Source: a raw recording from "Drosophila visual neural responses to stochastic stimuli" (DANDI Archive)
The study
The authors alter ion channel expression in single cell types of the fly motion-detection circuit and image neurons by two-photon microscopy while living flies view visual stimuli, to ask how the timing of inputs relates to the speed tuning of motion detection. T4 (light edges) and T5 (dark edges) are direction-selective; Mi1 is an excitatory input to T4.

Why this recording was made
It is one of many from manipulated and control flies, collected to compare T4/T5 responses. This female overexpresses the potassium channel slowpoke in Mi1; GCaMP6f in T4 and T5 brightens as calcium rises. Left: fluorescence, fixed contrast. Right: dF/F against each pixel's 25th percentile in this clip, from -40.9% (black) to +280% (white), dim pixels damped. The clip covers 0 to 59.69 s, the start of a longer recording (raw frames 1-780 of 12762), 4 raw frames averaged per movie frame, about 0.31 s apart assuming 13 Hz (the file also says 3 Hz, taken to be an error). Frames appear already motion-corrected, so black margins and jumps can be artefacts; stripes or uniform flicker are probably stray stimulus light. Bleaching is uncorrected. The stimulus shown, its timing, the scale and the orientation are not recorded. The clip was not chosen for its content and may be uneventful.

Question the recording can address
Does T4/T5 calcium fluorescence change during this minute and, if so, where, when and for how long?

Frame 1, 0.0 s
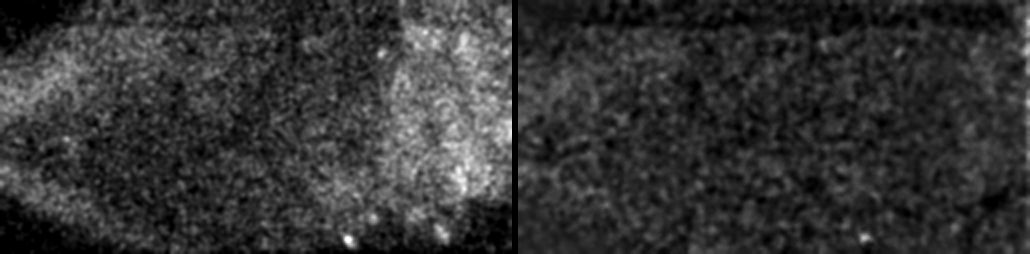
T4 and T5 neurons compute the direction of visual motion in the fly's optic lobe. From other work, T4 dendrites in the medulla compare light-edge inputs from neighbouring points in space, while T5 dendrites in the lobula do the same for dark edges. Both send axons to four lobula plate layers, each preferring one direction. The relative timing of their inputs helps set which speeds drive them best. Mi1 excites T4, and slowpoke encodes a calcium-activated potassium channel, so extra slowpoke probably alters how quickly Mi1's voltage responses rise or end. Mi1 carries no indicator here, so any effect must be read through T4, with T5 as a pathway that does not depend on Mi1 in the same direct way.

GCaMP6f outlines a broad, brighter block of neuropil, with dimmer tissue beside it and two bands converging at the opposite end. These are probably dense T4/T5 arbors, but orientation is unrecorded, so I cannot assign layers or separate T4 from T5. Calcium is near its baseline for this clip: dF/F is low and grainy, at most slightly raised near the converging bands, and no arbor or layer stands out. The bright strip along one margin is probably a registration artefact. One frame cannot tell whether a stimulus is on.

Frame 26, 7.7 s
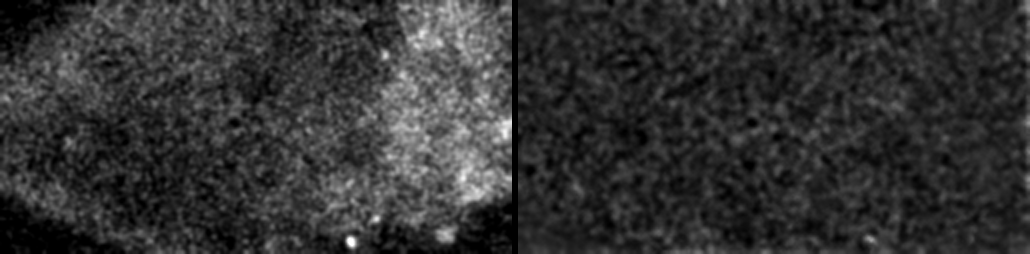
T4 and/or T5 arbors in the upper converging band are briefly active as the clip opens, then almost everything settles to baseline. Calcium in that band is only slightly raised at 0.0 s, climbs to about twice its baseline at the brightest spot by 0.3 s, and is clearly falling after 1 s, with a faint tail to about 4 s. A weak diffuse rise spreads through the dimmer neuropil at 0.6 s. Because the signal rises before it fades, it is not just calcium left from earlier activity, and bleaching cannot produce it. Several other flies in this dataset also brighten weakly in the first second, so all may be reacting to the start of the stimulus, though a start-up effect of the imaging remains possible.

After that the neuropil is quiet, except that a small patch near the dense block rises by about 90% at 7.1 s and is gone within two frames. It is too small and short to call an episode, and could be a single arbor's spontaneous event. The dense block keeps its brightness.

This quiet suggests that no effective motion is reaching the imaged cells. It says nothing yet about extra slowpoke in Mi1. The dF/F flicker on the compact bright spots along the tissue edge is probably residual motion rather than firing.

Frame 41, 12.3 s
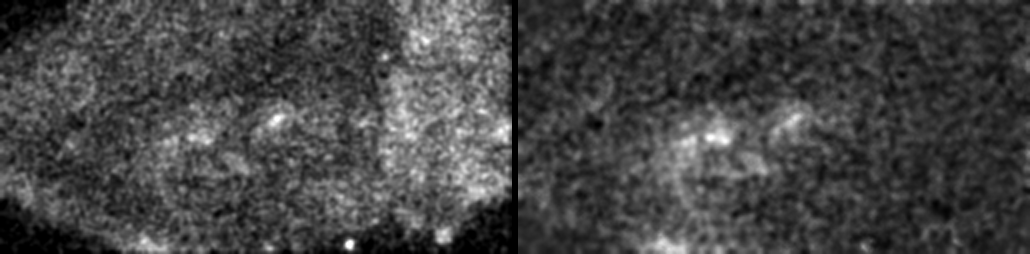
T4 and/or T5 arbors now fire in sequence, starting at the tissue edge and stepping into the dimmer neuropil beside the dense block. A faint lift at the edge at 10.8 s becomes a compact, spotted group at 11.1 s, which reaches the dF/F display ceiling by 11.4 s. At 11.7 s the active patch lies just inside the edge, at 12.0 s deeper again, and by 12.3 s still deeper arbors light up as several spots and a curved strand, with another patch at the edge nearer the converging bands. Raw fluorescence rises too and the compact edge spots hold their place, so tissue motion is an unlikely cause.

This orderly march over about 1 s fits an edge or object crossing visual space and exciting retinotopic neighbours in turn. Five other flies from the same dataset, two of them genetic controls, start a similar sweep at the same time, so a shared visual stimulus almost certainly drives it. Background light also begins to rise at about this time, even outside the labelled tissue, as stray light from a brightening screen would, so the feature is probably a light edge, which would favour T4. The dense block does not respond, so bright resting fluorescence does not predict activity here. T4 and T5 remain unseparated.

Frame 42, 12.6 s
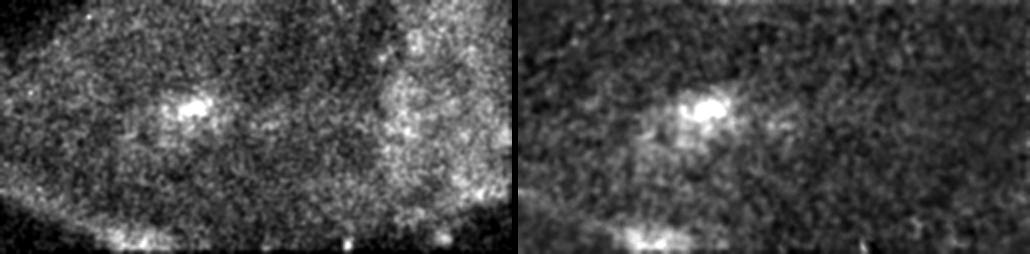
T4 and/or T5 activity is now concentrated in one small group of arbors, where the calcium rise is much stronger than 0.3 s ago. The new peak reaches the dF/F display ceiling, so its true height is hidden. It lies slightly farther from the tissue edge than the earlier spots, while the patch nearer the dense block and the curved strand have largely faded. The compact edge spots barely move, so sideways tissue motion does not explain the shift.

Neighbouring cells were probably excited in turn, as a feature crossing their receptive fields would do. However, the edge patch stays active, so a single sweep does not explain everything; a second feature, or another part of the same cells, could drive it. The fading is fast even for GCaMP6f, so a small focus change may contribute. The dense block still shows no response, and T4 cannot be told from T5.

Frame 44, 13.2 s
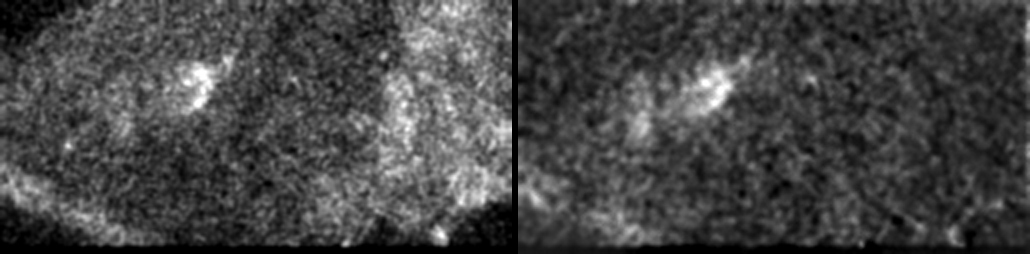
T4 and/or T5 excitation keeps stepping deeper, and its calcium signal dips as one group hands over to the next. Its dF/F still touches the display ceiling at 12.9 s, then weakens by 13.2 s, leaving a curved strand and a small spot that lie farther from the tissue edge than the 12.9 s group. A thin process extends obliquely from this group at 12.9 s and stays faintly visible, so calcium probably rose along a neurite as well as in terminals or dendrites; which compartment it is cannot be told.

Since 11.1 s the active site has moved inward at a nearly constant rate, which fits one feature crossing the visual field and recruiting neighbours. A fainter patch on the side away from the dense block strengthens meanwhile, and the edge signal weakens in its original patch while rising modestly farther along, toward the convergence of the bands. These probably follow the same feature in other parts of the array, so several retinotopic sets of arbors may be swept in parallel.

A black registration margin now covers part of the tissue edge and hides one of the compact spots, so that spot's loss says nothing about activity or focus.

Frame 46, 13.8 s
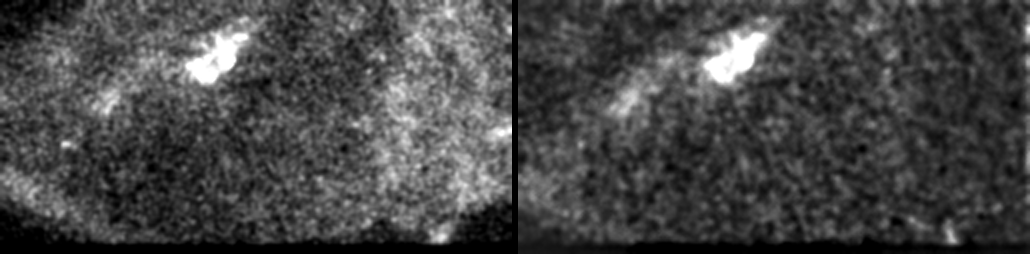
T4 and/or T5 arbors fire again at the next step inward, more extensively than before. Within 0.3 s, calcium in the deeper group jumps to the dF/F display ceiling in two adjoining lobes. By 13.8 s these merge and extend farther from the tissue edge, along the line of the oblique process. The decline at 13.2 s was therefore a brief handover between arbors, not the end of the response.

Much of the new activity lies where that process was only faintly lit, so neighbouring cells were probably recruited, or excitation spread through more of the same cells' arbors. GCaMP6f can report such a fast rise, and the registration shift in this interval is far smaller than the distance the signal has travelled since 11.1 s, so tissue motion does not explain the progression.

The fainter patch persists and stretches toward the main group, suggesting activity along one band of the array. The tissue-edge signal fades and the dense block stays at baseline, so excitation remains local. The steady inward march, present at the same time in other flies, makes an external moving feature the best explanation.

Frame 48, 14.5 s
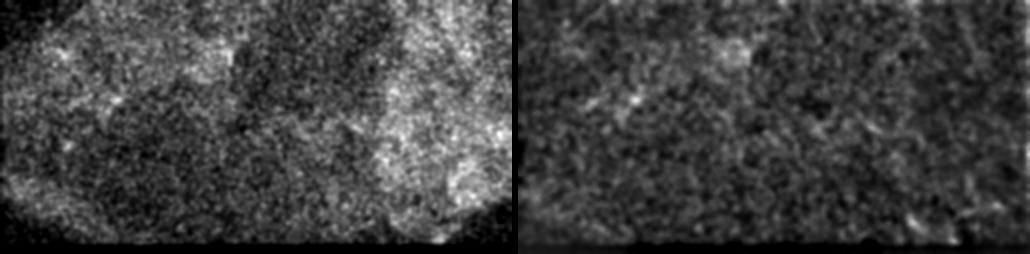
T4 and/or T5 arbors lose most of their calcium signal within about 0.6 s, as the sweep reaches the deep side of the imaged field. The main group falls from the dF/F display ceiling at 13.8 s to a ring of separate spots by 14.2 s, then to a faint, diffuse remnant. The weaker patch along the same band fades too, leaving one compact spot. No new group takes over, which is what would be seen if the feature had passed the last arbors in this plane or left the field, after which calcium is pumped out or buffered.

Single sites in this episode stayed above half their peak for only about 0.3 to 1.2 s, so each arbor was excited briefly and the roughly 3 s episode is a chain of short local responses. GCaMP6f can decay this quickly. The thin streaks in dF/F well away from the active arbors lie along the tissue edge, beside the registration margin, and probably come from small alignment errors there rather than calcium.

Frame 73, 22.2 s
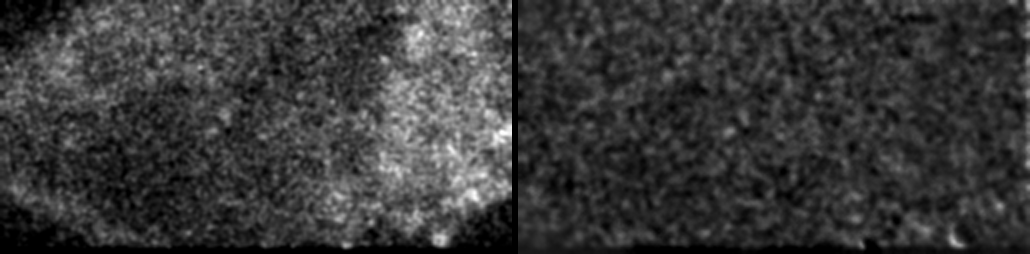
T4 and/or T5 neurons return to their calcium baseline, but not all at once. At 15.1 to 15.7 s the compact spot left at 14.5 s gives way to a weak oblique strand through the same place, also visible in raw fluorescence. At 16.0 to 16.3 s small spots flicker in the deep arbors, where the main group had been, and a diffuse patch lies on the lower converging band. By about 18.5 s no arbor stands out. The main sweep lasted about 3 s and this weak tail another 3 s. It could be slow calcium clearance, or low-level firing after the feature has passed.

The strand probably reflects calcium along neurites or a row of neighbouring arbors. A small uniform rise remains through 22.2 s and is present outside the labelled tissue as well, so it is probably stray light from a screen that has stayed bright rather than calcium. The cells are nevertheless silent, as expected of motion detectors facing a bright but still scene. Edge spots that vanish and reappear do so as the registration margin covers and uncovers them. The dense block shows no local response, and slowpoke's effect remains unreadable.

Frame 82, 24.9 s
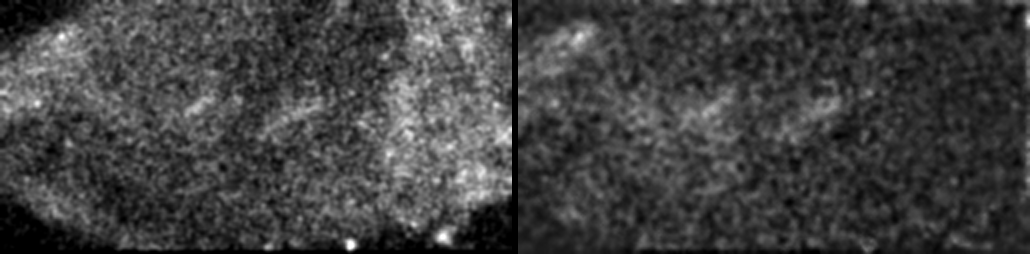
T4 and/or T5 arbors become active again after several quiet seconds, with excitation appearing at successively deeper sites. Calcium rises in a short strip along the tissue edge by 23.4 s. A compact group farther in is bright at 23.7 s and branched at 24.0 s. By 24.6 s it has faded while two oblique patches light up deeper still. These remain as short strands at 24.9 s and also show in raw fluorescence.

This edge-to-deep order and its pace match the first episode, about 12 s earlier, and roughly the same part of the neuropil is used, though more weakly. Other flies in the dataset begin an episode within about a second of this one, so a second moving feature, travelling in the same direction across visual space, is the likely cause. One of those flies barely responds this time although it responded strongly to the first sweep, so the two features probably differ in more than timing.

The converging bands also brighten, the upper one most at 24.9 s. They may be other compartments of the active cells or separate arbors. The dense block again stays at baseline, and slowpoke's effect remains unreadable.

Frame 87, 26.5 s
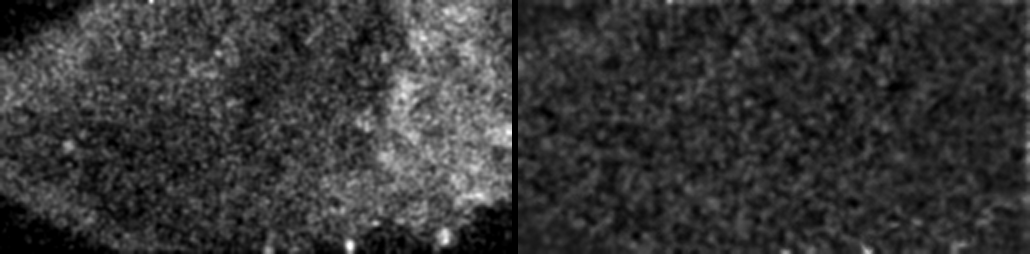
T4 and/or T5 excitation moves one step farther from the tissue edge, then ends. Of the two deep patches lit at 24.9 s, the one nearer the dense block is gone by 25.2 s. The other becomes diffuse, and by 25.5 s a spot lies deeper still, spreading into a short strand at 25.8 s. The compact edge spots hold their place during this shift, so sideways motion does not explain it. It extends the edge-to-deep order and fits a feature exciting retinotopic neighbours in turn.

The upper converging band stays bright through 25.2 s, then fades before this last group, so the two do not share one time course. It may hold other compartments or separate cells.

Calcium is near baseline everywhere by 26.5 s. This episode lasted about 3 s and peaked lower than the first. Background light, raised since the first sweep, falls during this one, also outside the labelled tissue, so the passing feature was probably a dark edge. T5 is known to respond to darkening and T4 to brightening (PMC5582866), so this sweep may belong mainly to T5, which this movie cannot confirm. The dense block stays quiet.

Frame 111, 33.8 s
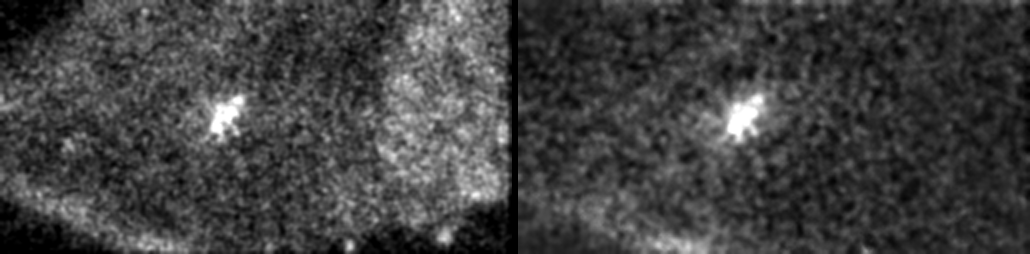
T4 and/or T5 arbors fire again after about six quiet seconds, and this time the sweep starts deep and runs toward the tissue edge. Calcium stays at baseline through 32.6 s, apart from one tiny spot that flashes at 29.2 s. At 32.9 s a faint patch lights up at the deep side of the dimmer neuropil. By 33.2 s it is an oblique strand closer to the edge, by 33.5 s a compact spot closer again, and at 33.8 s a branched group midway across reaches the dF/F display ceiling. It also stands out in raw fluorescence, where no bright structure sat at rest, and its outline probably reflects a terminal or dendritic arbor.

The lower converging band and nearby tissue edge brighten too, probably as a second set of arbors following the same feature.

The main group therefore moves opposite to both earlier sweeps, at a similar pace. Other flies respond at this time with their direction likewise reversed, so the feature is probably moving the other way across visual space. Background light rises as it passes, also outside the tissue, which suggests a light edge and hence T4, though this is indirect. The dense block again shows no clear response.

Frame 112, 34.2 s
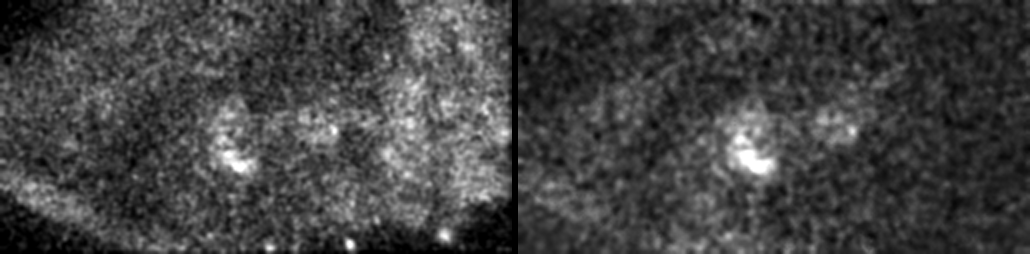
T4 and/or T5 excitation switches to different arbors within about 0.3 s. The branched group that was at the dF/F display ceiling fades to a faint, ragged remnant, while a curved, equally saturated group appears beside it, closer to the tissue edge. A weaker cluster of spots also lights up toward the dense block. Both new sites show in raw fluorescence, and the compact edge spots hold their sideways position, so calcium probably rose in neighbouring cells or in other branches of the same ones.

The main step continues the deep-to-edge march of the last second, opposite to the first two episodes. T4 and T5 subtypes tuned to different directions end in different lobula plate layers (PMC6338461), so a reversed feature should excite another subtype in a neighbouring layer. In keeping with this, the active path lies nearer the dense block than the one used in the first episode at the same depth. The plane cannot be identified as lobula plate, so this stays a hypothesis. The lower converging band dims, and the dense block still shows no clear response.

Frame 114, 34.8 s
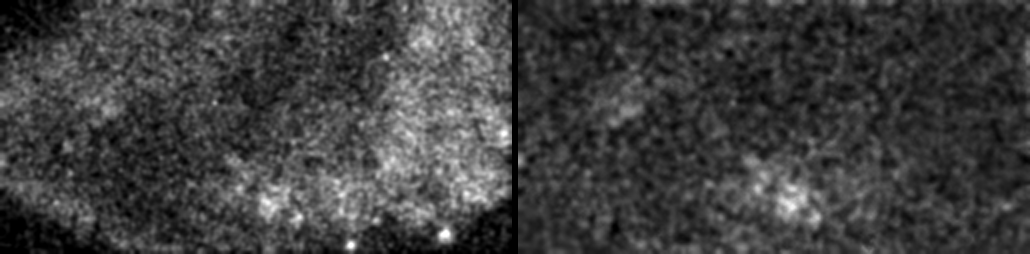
T4 and/or T5 excitation keeps shifting toward the tissue edge while its calcium signal weakens. The curved group at the dF/F display ceiling narrows to a still-saturated strand by 34.5 s, with a faint patch beginning beyond it. By 34.8 s the strand is nearly gone and that patch has become a dimmer, spotty cluster closer to the edge. The cluster toward the dense block thins to an oblique strand with one spot, then fades. On the far side of the neuropil, a weak patch appears where the side patch lay in the first episode.

The main group has now marched edgeward for about 2 s at a nearly constant rate, as retinotopic neighbours would if a feature crossed their receptive fields in turn. Different depths of one slanting arbor passing through focus could mimic a short piece of this. However, the dense block keeps its fine texture through the sweep and other flies show the same march at the same time, so a focus shift is an unlikely main cause. It could still sharpen the fading at single sites.

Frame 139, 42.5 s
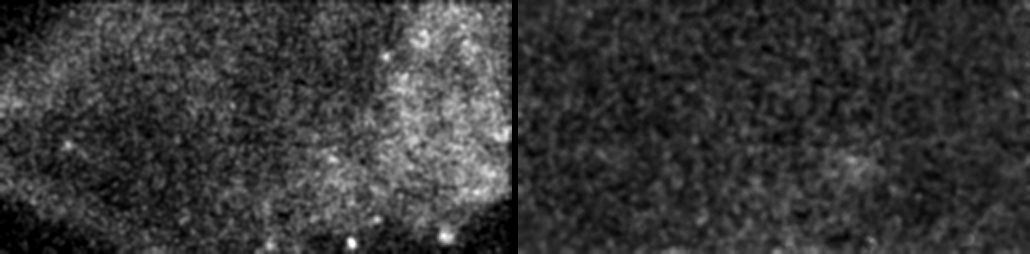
T4 and/or T5 arbors finish the third sweep at the tissue edge and return toward baseline. The last cluster breaks into spots at 35.1 s, is a short strip on the edge itself at 35.4 s and is gone by 36.0 s, so the response ran about 3 s from the deep side to the edge. The weak patch on the far side of the neuropil outlasts it and fades by about 36.6 s. The lower converging band then brightens modestly, peaking near 37.2 s and gone by about 38.5 s. Arbors outside the main path therefore keep their own time course, or respond to something after the sweep.

After a quiet spell around 39 s, weak patchy activity returns near the tissue edge and beside the dense block from about 39.7 s. At 40.6 and 41.2 s a ring-like group lights up near the site of the last cluster, and a patch closer to the block remains at 42.5 s. These rises reach only about +100 to +120%, well below the main peaks, and the other flies show no common episode now. Spontaneous firing or local focus drift is more likely than a shared stimulus, so I would not count them as a fourth episode.

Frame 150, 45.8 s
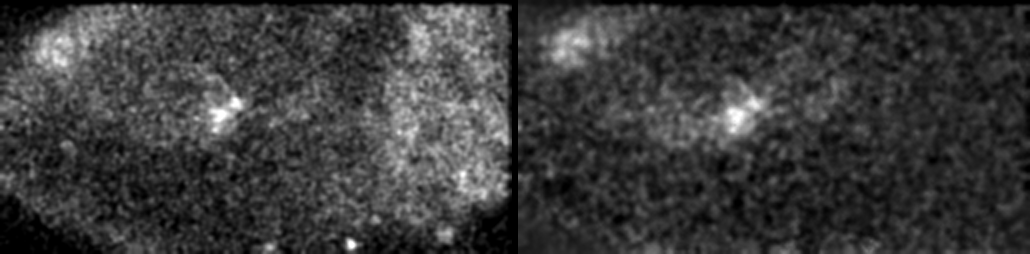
T4 and/or T5 arbors enter a fourth strong episode after calcium returns to baseline, again starting deep and moving edgeward. The weak patch beside the dense block fades by 44.3 s, so it did not build into this response. At 44.9 s faint excitation appears at the deep side of the field, far from the spotted tissue edge, and at 45.2 s it spreads while the upper converging band joins in. At 45.5 s the active site lies farther edgeward. By 45.8 s a branched group midway across reaches the dF/F display ceiling within a weaker diffuse rise, while the band holds a broad, bright patch. Both also brighten in raw fluorescence.

The branched group sits almost exactly where one fired at 33.8 s, and the direction is the same, so the same column of the array is probably being swept again. The third and fourth paths overlap much more than either overlaps the first, as expected if one direction-tuned set of arbors serves both. Other flies in the dataset start an episode within about two seconds of this one, so a visual feature almost certainly drives it. The dense block remains quiet.

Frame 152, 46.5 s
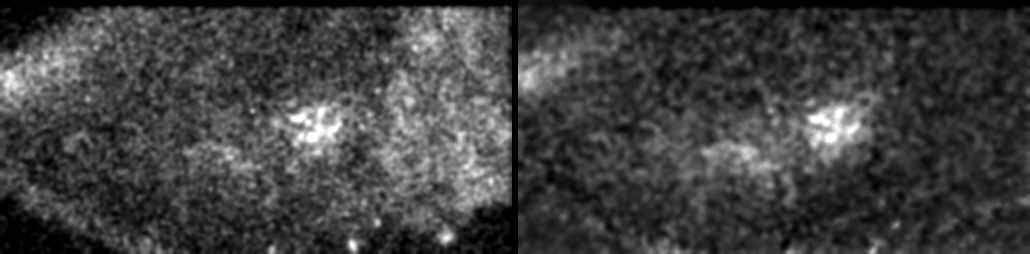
T4 and/or T5 excitation passes to a second set of arbors nearer the dense block. That site was only faintly lit at 45.8 s. By 46.2 s a strand there reaches the dF/F display ceiling, while the earlier branched group breaks into weaker spots. By 46.5 s the new site has spread into a cluster of bright branches, so calcium probably rose in more branches of the same cells or in close neighbours. The compact edge spots hold their place, so sideways motion does not explain the switch, though a slight focus change could alter the branch pattern.

The weaker remnant lies closer to the spotted edge, and the upper band's bright patch moves along the band toward the convergence, fastest in the last step. Because the main step runs toward the dense block, my simple edgeward sweep is incomplete. A feature may instead be exciting several retinotopic maps in parallel, perhaps in different layers or neuropils, but unknown orientation leaves that a guess. The dense block itself stays at baseline.

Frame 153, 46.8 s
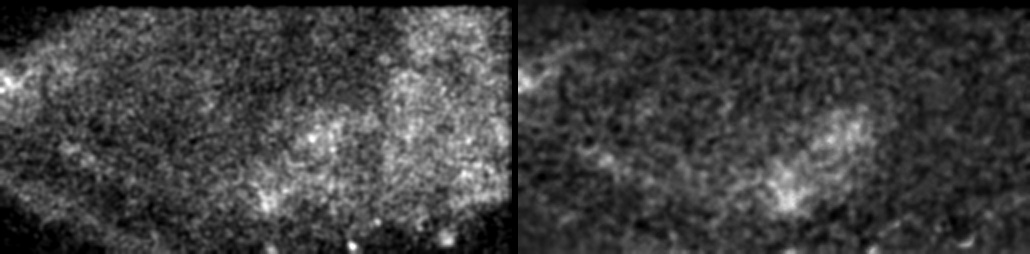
T4 and/or T5 excitation now spreads edgeward again. The branched cluster near the dense block drops from the dF/F display ceiling to a diffuse glow with a few spots, while a new group brightens closer to the spotted tissue edge. The weak remnant of the first group fades, and the new group lies edgeward of it, so calcium probably rose in the next retinotopic neighbours or in other branches of the same cells. This restores the edgeward trend, with the step toward the dense block perhaps a parallel set of arbors.

A short strand also lights up in or beside the lower converging band, in raw fluorescence too, as the upper band's patch shrinks to its tip near the convergence. The two bands are therefore active at different times, which fits separate arbors.

The compact edge spots barely move sideways, but the dense block's border sharpens and its resting texture changes, so a focus shift may exaggerate the fast fading. The block shows no clear response.

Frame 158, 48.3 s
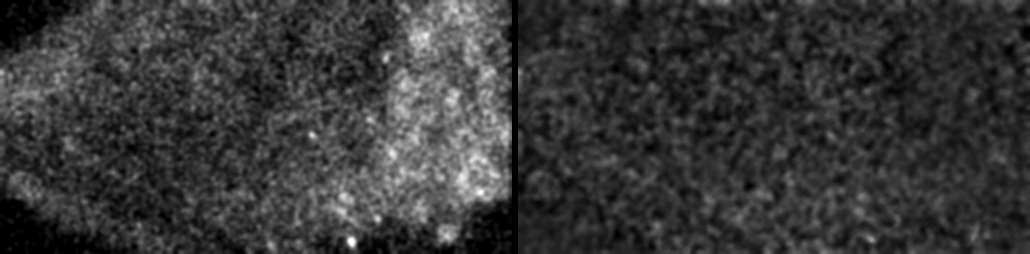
T4 and/or T5 excitation reaches the tissue edge and then ends. At 47.1 s both active groups have stepped edgeward together: one becomes a short, beaded strand at the dF/F display ceiling, probably a neurite or a row of small branches, and the other a weaker cluster nearer the dense block. Both also stand out in raw fluorescence. By 47.4 s only separate spots remain, at 47.7 s a faint strand lies right at the edge, and by 48.0 s only a weak diffuse glow is left.

This parallel advance supports two sets of arbors following one feature across visual space, and excitation probably stops where the imaged array or the feature's path ends. The upper band is already quiet by 47.1 s, while the lower band's weak signal shifts away from the convergence before fading.

The episode lasted about 3 s, from the deep side at 44.9 s to the edge. Background light, raised since the third sweep, starts to fall as this one ends, also outside the tissue, so the feature was probably a dark edge and the responding cells perhaps mainly T5. The dense block stays at baseline.

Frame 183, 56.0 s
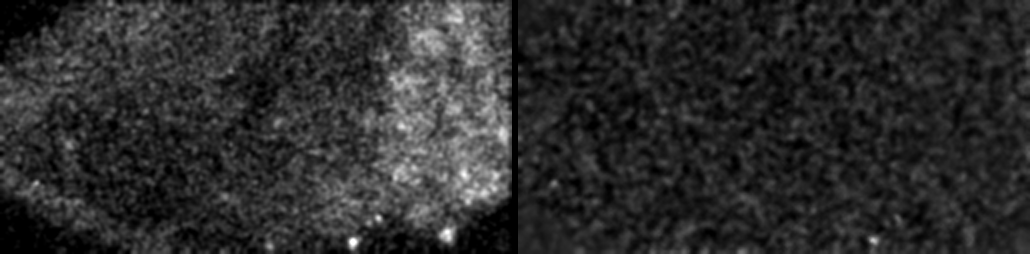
T4 and T5 neurons settle back to their calcium baseline and stay there for nearly eight seconds. The weak diffuse glow left at 48.3 s sinks until about 51 s. Light outside the labelled tissue sinks with it, so most of this decline is probably the screen darkening, with some calcium clearing in the arbors just used. At 49.5 s one tiny spot with a faint patch near the tissue edge brightens but is gone by 50.8 s. It is too small and brief to count as a response, and the later dF/F flicker sits on the compact edge spots, so it is probably residual motion.

Each earlier sweep lasted about 3 s, so one of that size is unlikely to have been missed. The silence shows how little these cells' calcium fluctuates in a dark, still scene, as expected of motion detectors that fire mainly when an edge passes. Onsets so far came 10 to 12 s apart, and because the direction reversed after the second sweep, the interval at this place need not be constant. Quiet at 56.0 s therefore does not argue against a continuing stimulus series. The dense block shows no local dF/F rise.

